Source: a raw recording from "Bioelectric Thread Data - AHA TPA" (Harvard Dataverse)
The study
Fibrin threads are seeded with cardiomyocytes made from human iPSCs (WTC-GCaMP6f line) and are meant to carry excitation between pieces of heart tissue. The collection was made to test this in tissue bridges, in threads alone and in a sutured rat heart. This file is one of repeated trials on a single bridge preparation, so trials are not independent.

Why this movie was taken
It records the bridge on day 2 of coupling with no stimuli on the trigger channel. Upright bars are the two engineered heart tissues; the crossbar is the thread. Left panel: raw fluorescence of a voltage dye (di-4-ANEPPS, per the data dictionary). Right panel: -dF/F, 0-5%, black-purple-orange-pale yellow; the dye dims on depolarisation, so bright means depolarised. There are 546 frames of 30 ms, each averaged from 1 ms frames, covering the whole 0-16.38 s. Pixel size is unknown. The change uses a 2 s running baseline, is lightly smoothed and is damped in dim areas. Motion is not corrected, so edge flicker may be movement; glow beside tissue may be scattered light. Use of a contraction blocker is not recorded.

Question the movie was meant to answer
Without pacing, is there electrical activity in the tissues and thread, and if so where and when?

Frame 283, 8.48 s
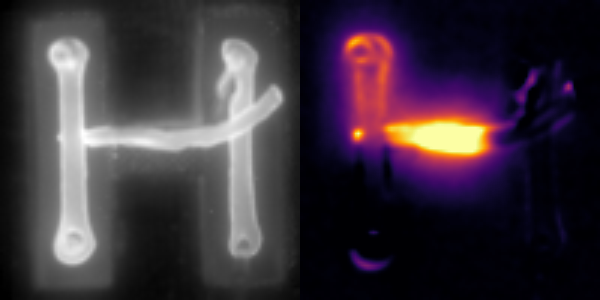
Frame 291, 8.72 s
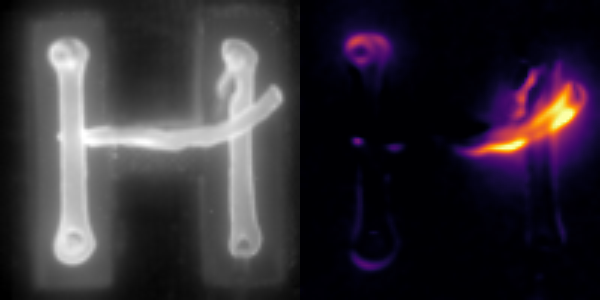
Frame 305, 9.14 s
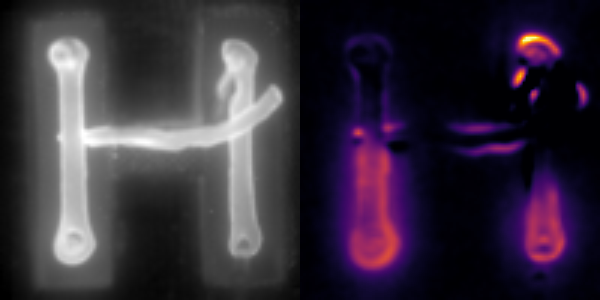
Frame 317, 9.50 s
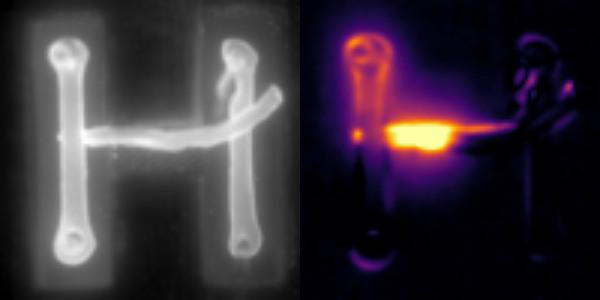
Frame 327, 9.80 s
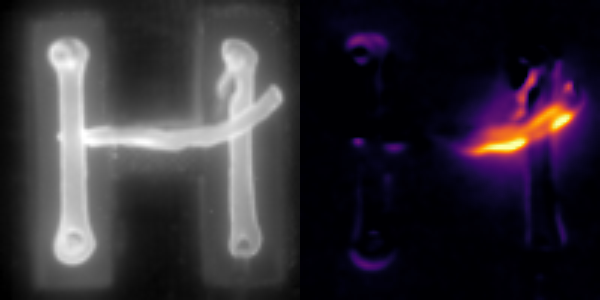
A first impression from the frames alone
Capture of the right tissue may have almost no time margin: the lag nearly equals the thread's action potential. Seen and measured in the notes: right-tissue cells fire nearly 0.25 s after the second early beat arrives, against about 0.2 s for most other beats and about 0.16 s for the first. Thread action potentials last only about 0.23-0.25 s along most of the span. At 9.80 s the thread over the crossing is still depolarised while the shaft beside it is not. Established: a small source must hold its depolarisation until the larger sink reaches threshold. Inference: in the early beat the source barely outlasts the charging time, so a slightly earlier beat could fail here. The free tail beyond the crossing fires later and could extend the source current. That tail might therefore help capture rather than being waste length.

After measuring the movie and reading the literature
Thread-to-tissue delay leaves more time than claimed
When a beat comes early, the living thread takes about 40 ms longer to set off the second piece of heart tissue, but in all 28 beats measured the thread lying over that tissue was still excited when the nearest measurable tissue fired, so the near-miss comes mainly from comparing places that do not touch.

Untested here: what happens when a beat reaches the exit sooner than about 1 s after the last, and what cutting the tail would do. The tissue beneath the thread is hidden, so contact times are estimates.

The first reader saw the thread light up over the right tissue well before the tissue fired, and proposed that the thread's action potential barely outlasts the wait. The sight is real. From thread before the crossing to tissue below it takes 0.211-0.225 s in ordinary beats and 0.26 s in both early beats, so the chosen beat is not exceptional. Frame averaging does not produce this: simulation gives about 3 ms error.

The comparison, however, joins places that do not touch. About 0.1 s of the lag is travel down the tissue. Compared locally, thread over the crossing was still depolarised when the nearest measurable tissue fired in 28 of 28 beats from five movies, by 0.062-0.183 s on direct traces. Using the clean upstream action potential length at the crossing centre, it was still positive in 28 of 28, by 0.040-0.134 s, and 0.078 s in the beat at issue.

Some measurements favour the first reader. If contact lies at the near edge, the margin is 0.042 s in that beat and 0.001 s in movie 032's early beat; against tissue farther down it is positive in only 15 of 28. Short intervals trim these estimates by 0.016-0.017 s on average. Movie 055, where excitation enters the thread from this same tissue, has the earliest thread onset at the crossing centre in 6 of 6 beats, which favours the larger estimate without proving it.

The rate dependence is mostly general: five early beats lengthen the lag 1.18-fold, the junction-free span 1.15-fold, and tissue slows too. The crossing-to-tissue part rises 1.23-fold, so a small junctional component is likely. Lags up to 0.297 s captured.

The cause is inferred. Delay from tissue into thread, about 0.11-0.15 s in 055, is no shorter than delay outward, which suits weak coupling better than a small source facing a large sink. The tail outlasts tissue firing but is only partly depolarised at estimated contact onset, so it may help or hinder. In the one rapidly beating movie opened, 047, block occurs at thread entry, about 6:1.

The record reports propagation only. Rate-dependent delay and block at narrow-to-wide junctions is already shown in human iPSC culture (PMC6610482). What remains is numbers for one preparation.

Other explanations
1. Source barely outlasts charging (first reader): about 18%. For: near-edge estimate falls to 0.001-0.056 s in early beats, y54 fires after near-edge thread ends in 13/28, and short intervals shrink overlap. Against: direct crossing traces and strict x81 estimate positive in 28/28; entry site is central; longer lags capture. A shorter interval was never delivered to the exit.
2. Source-sink geometry as the main cause of delay: about 20%. For: thin free-ended thread and established theory. Against: delay is at least as long from tissue into thread in 6/6 beats of 055 and in one of 034. Different movie and rhythm, extrapolated onsets.
3. Tail helps capture: about 10%, untested. For: its AP outlasts y50 onset by 0.154-0.215 s in 28/28 beats. Against: at extrapolated contact onset in main it has reached only 0.31-0.36 of peak in ordinary beats and 0.57-0.62 in early ones, so it may be a load.
4. Artefact: averaging to 30 ms does not make the lag; simulated APs gave 0.2008 +/- 0.0027 s for a true 0.200 s. Projection and scatter cannot make lag changes seen in distant tissue but can shift local contact times by tens of ms.
5. Thread entry is the weak site: in 047 the left tissue fires about every 0.58 s while the free thread fires every 3.52 s, about 6:1. Seen in 1 of 1 rapid movies opened; cause untested.

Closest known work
Nearest: PMC6610482 (opened, passages read): human iPSC atrial-like strand opening into a wide area; 1:1 at 4-5 Hz, delay and block at faster rates, attributed to source-sink mismatch, citing Rohr and Kucera 1997. Same: rate-dependent trouble passing narrow to wide. Different: flat culture, block shown. Left as new: only the numbers for a thread laid on an engineered tissue, and that delay is not shorter in reverse.
PMC10154624 (opened, passages): rate-dependent step delay in rabbit AV node and Purkinje junctions; native tissue.
PMC12787915 (opened, passages): cells on fibres on a monolayer; delayed or every-second-wave transmission through new contacts, from large tissue to small. Close to weak coupling; single cells.
PMC6004416 (opened, passages): iPSC-cardiomyocytes on fibrin microthreads, conduction speed; no bridge in passages read.
PMC12477673 (abstract only, not opened): intermittent coupling of engineered tissue in rabbit heart.

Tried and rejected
Direct downstroke on the crossing as sole evidence: pixels mix thread and tissue, so clean x73 APD was substituted, and the near-edge worst case reported. y50 as sole tissue marker: scatter may bias it early, so y54 and line fits were added; upper and lower fits disagree (contact delay 0.04 v 0.07-0.09 s). Tip x92: slow edge tail, likely motion, not used. Tail-end overlap alone as the margin: rejected because the tail may not be the source. Left x22,y46 trace in 047: thread light; y30 and y65 used.

